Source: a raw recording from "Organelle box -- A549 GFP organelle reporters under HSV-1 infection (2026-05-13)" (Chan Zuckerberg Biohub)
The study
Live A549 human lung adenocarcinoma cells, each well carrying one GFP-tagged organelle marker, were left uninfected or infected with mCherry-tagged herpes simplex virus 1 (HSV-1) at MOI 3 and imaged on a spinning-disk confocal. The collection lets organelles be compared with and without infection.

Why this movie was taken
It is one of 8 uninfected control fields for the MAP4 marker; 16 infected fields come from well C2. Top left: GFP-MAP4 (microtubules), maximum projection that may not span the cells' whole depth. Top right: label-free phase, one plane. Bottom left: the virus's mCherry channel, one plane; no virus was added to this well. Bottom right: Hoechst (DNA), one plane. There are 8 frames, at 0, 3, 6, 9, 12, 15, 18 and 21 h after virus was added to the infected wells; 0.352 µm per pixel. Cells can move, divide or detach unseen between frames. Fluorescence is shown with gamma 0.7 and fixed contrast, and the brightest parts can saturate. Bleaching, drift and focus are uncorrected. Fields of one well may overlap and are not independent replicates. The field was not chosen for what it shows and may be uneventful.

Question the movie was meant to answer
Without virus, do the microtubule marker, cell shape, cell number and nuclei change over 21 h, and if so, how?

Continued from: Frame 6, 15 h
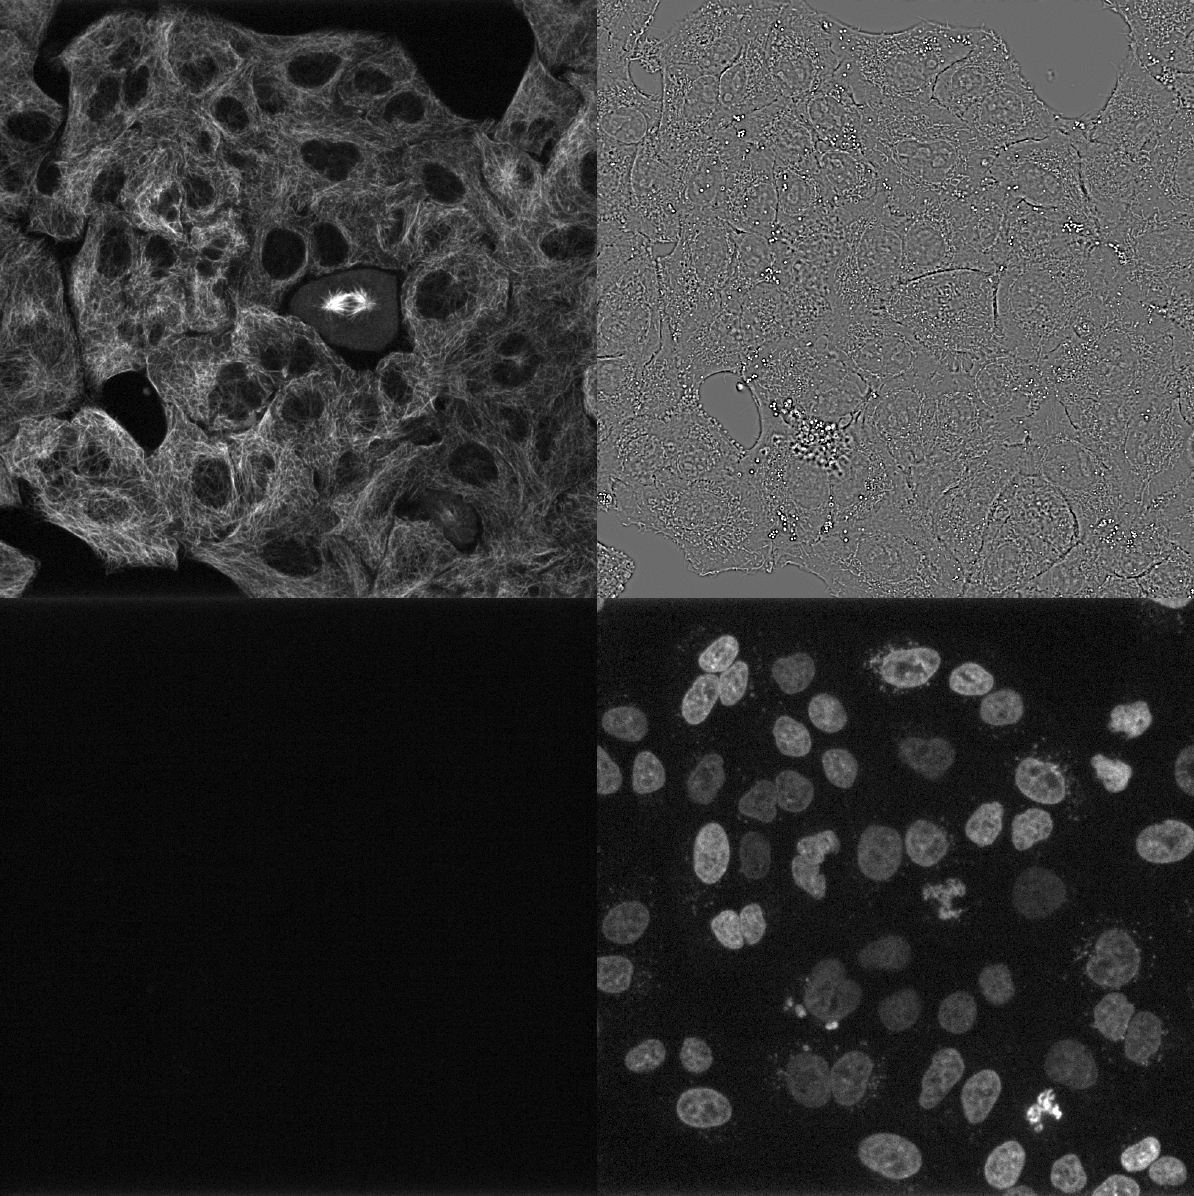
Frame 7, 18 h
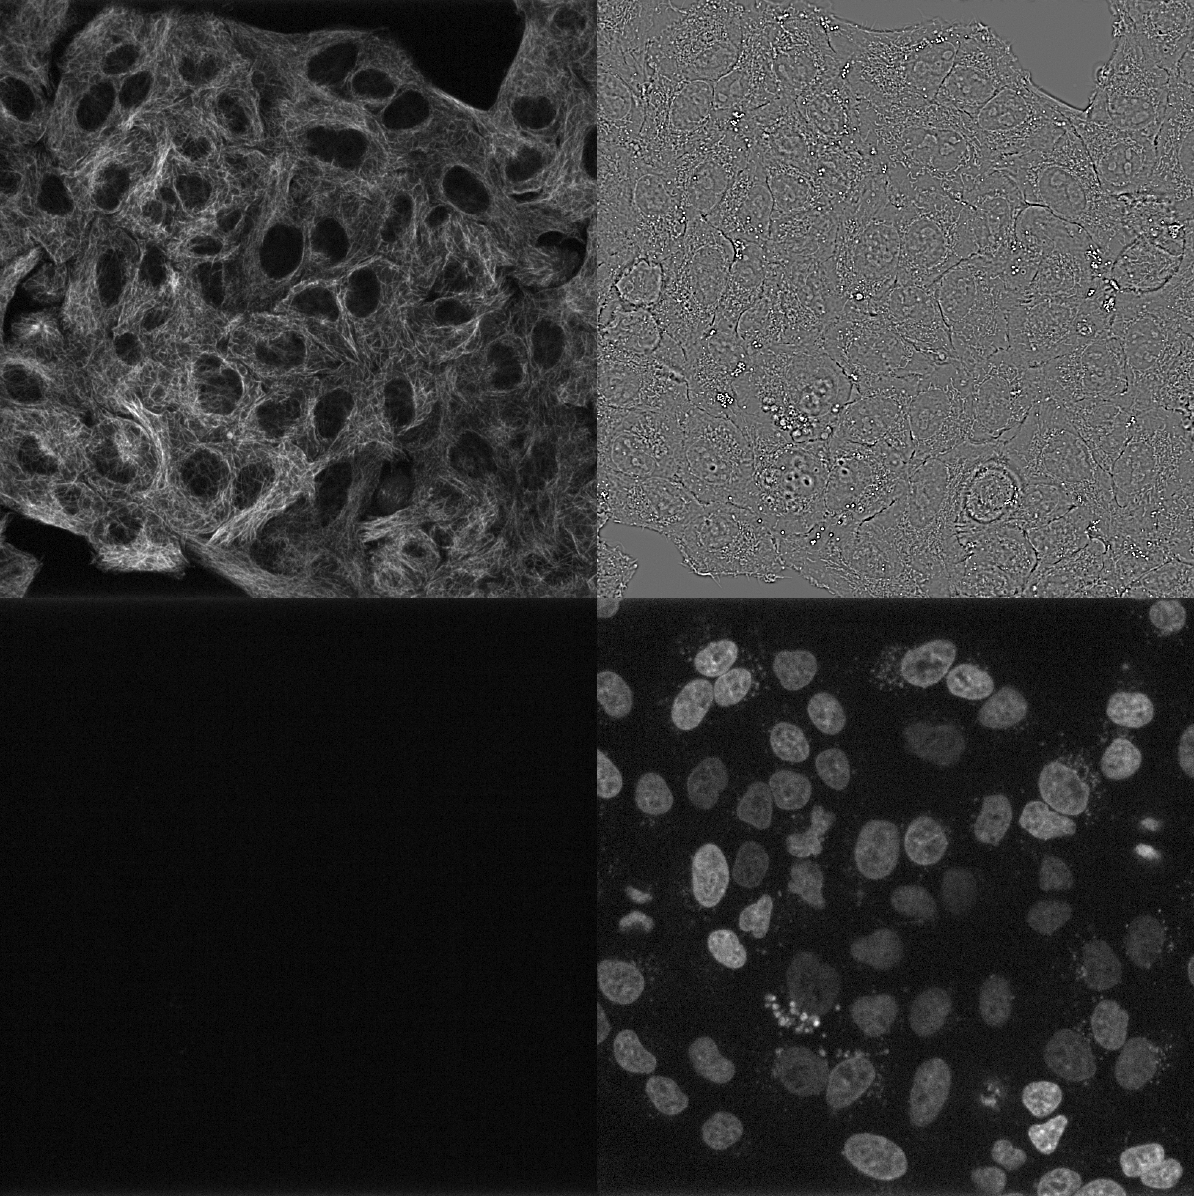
Division is now the main change, and the cells have closed the oval hole. The central prometaphase cell has become two dim nuclei, with MAP4 back in interphase filaments. The lower-margin cell has produced two bright, compact daughters, so its weak MAP4 focus probably reflected a spindle outside the projected depth. At least three other interphase nuclei have been replaced by pairs.

At opposite flanks, two cells are in late anaphase or telophase, with short, paired chromosome masses between rounded halves; one half on the outer flank has a bright MAP4 aster, presumably regrowing from its centrosome. Near the lower daughters, another cell has rounded up with diffuse MAP4 and a faint, speckled DNA body, probably mitotic chromosomes out of plane, though early death is possible.

The lumpy upper daughters have smoothed, supporting chromatin decondensation. The apoptotic-like fragments are now more numerous, beside an intact nucleus amid vacuoles, suggesting neighbours may be engulfing debris. mCherry remains blank.

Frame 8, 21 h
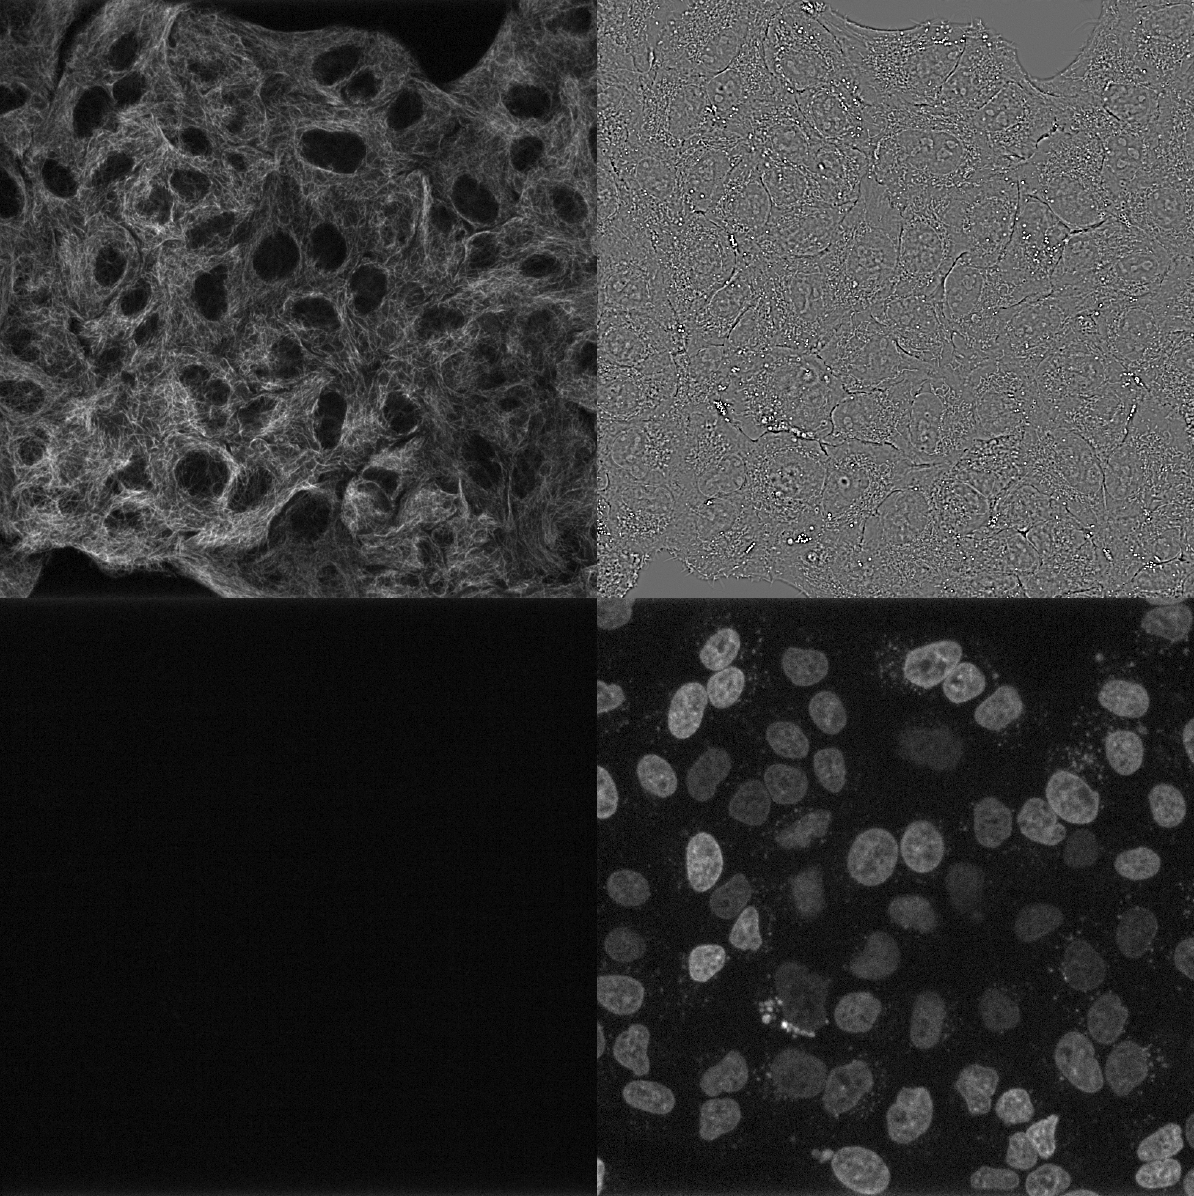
The monolayer is now almost confluent, covering about 97% of the field, and no condensed chromosomes or spindles are visible. This is more likely a chance lull between 3 h samples than contact-dependent arrest, because other uninfected fields of this well, equally or nearly as crowded, still contain dividing cells at 21 h. Both flank cells in late anaphase or telophase at 18 h have become pairs of rounded interphase nuclei, and the bright MAP4 aster has given way to filaments. In place of the rounded lower cell is a notched, decondensed DNA outline that is probably two partly overlapping nuclei: MAP4 filaments run between two nuclear areas and a line like a cell border crosses in phase. That favours a completed division and makes death unlikely, though a single lobed nucleus after failed division remains possible.

Edge cells spread into the lower gap, while those above share a smoother concave margin. The irregular central nuclei have smoothed. DNA fragments form tighter groups beside the persisting, now very dim nucleus, consistent with clearance, though some may have moved.

Across 21 h, these uninfected cells multiplied and closed gaps. Microtubules reorganised locally around mitosis and moving edges, without lasting collapse of the interphase network, and mCherry stayed blank.

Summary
These uninfected A549 cells coupled growth, spreading and repeated rebuilding of their microtubules. At 0 h they formed separate islands, with GFP-MAP4 on dense interphase meshes around the nuclei. By 3–6 h the rounded margins had become straight or concave and cells had drawn out tapering processes, probably as actomyosin tension pulled between adhesions. Division followed: probable daughters at 6 h, prometaphase and cleaving cells at 9 h, another prometaphase at 12 h, a bipolar spindle at 15 h and late anaphase or telophase at 18 h. In the dividing cells that were caught, MAP4 left the interphase mesh for a spindle, aster or diffuse pool, then returned to filaments, as expected of mitotic microtubule turnover and phosphorylation of MAP4 (known elsewhere, not tested here). Neighbouring islands began to merge by 3 h, the separate group joined by 12 h, the last internal hole closed between 15 and 18 h, and the cells were nearly confluent at 21 h. No mitosis was visible then, but other uninfected fields of this well still had dividing cells at that time.

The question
Partly. Without virus, all four features changed. Visible whole nuclei stayed near 40 until 9 h, then rose to about 70 at 21 h; nuclear pairs between frames show that division contributed, though migration into the field did too. Cell margins changed most from 0 to 6 h. Cover rose steadily but ever more slowly, from about 70% of the field at 0 h to 87% at 9 h, 91% at 12 h and 97% at 21 h; three other uninfected fields of the well also filled in. Several lobed nuclei smoothed, while mitotic nuclei condensed and re-formed (9–21 h). MAP4 meshes opened as cells spread, but collapse was confined to mitosis (clearest at 9, 12 and 15 h). Depth, focus and bleaching prevent reading brightness as microtubule amount: MAP4 voids over nuclei paled at 3 h here and in one other uninfected field, but not in two more. Sampling every 3 h hides most divisions, and these fields of one well are not independent replicates, so they cannot set the normal range or show a viral effect.

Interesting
1. Bright DNA fragments beside a persisting nucleus (15–21 h), with vacuoles at 18 h, could be an apoptotic neighbour being engulfed; airway epithelial cells can ingest apoptotic cells (PMC7448217). That nucleus lost about half its in-plane Hoechst signal between 12 and 15 h, as the fragments appeared, so it may instead have shed DNA, flattened or left the plane. Moderately sure of apoptotic-like debris, less sure of its source or uptake. Test with a caspase reporter, a pH-sensitive debris label and z-stacks.

2. Hoechst specks cluster beside some nuclei from 0 h, including at the upper edge, and become about four times as many by 21 h. They also increase in three other uninfected fields of the well. They could be dye trapped in lysosomes, mitochondrial DNA, DNA fragments or mycoplasma. The rise is clear, though focus affects detection; their identity is unknown. Test with lysosomal and mitochondrial markers, DNA antibodies and mycoplasma PCR.

3. A central group of nuclei was several times dimmer than its neighbours at 0 h and stayed dim at 6 and 12 h with clear outlines. A nearby dim cell's chromosomes were sharp but far dimmer than another mitotic cell's at 15 h, and dim nuclei followed there at 18 h. This favours a real, perhaps inherited, difference in Hoechst content over height alone. Related cells may export Hoechst through ABCG2, as a side population from cisplatin-resistant A549 cells does (PMC3756282). Moderate confidence in lower dye content, low in the mechanism, because one plane cannot fully exclude height. Test with z-stacks, an ABCG2 inhibitor and fixed-cell DNA staining.

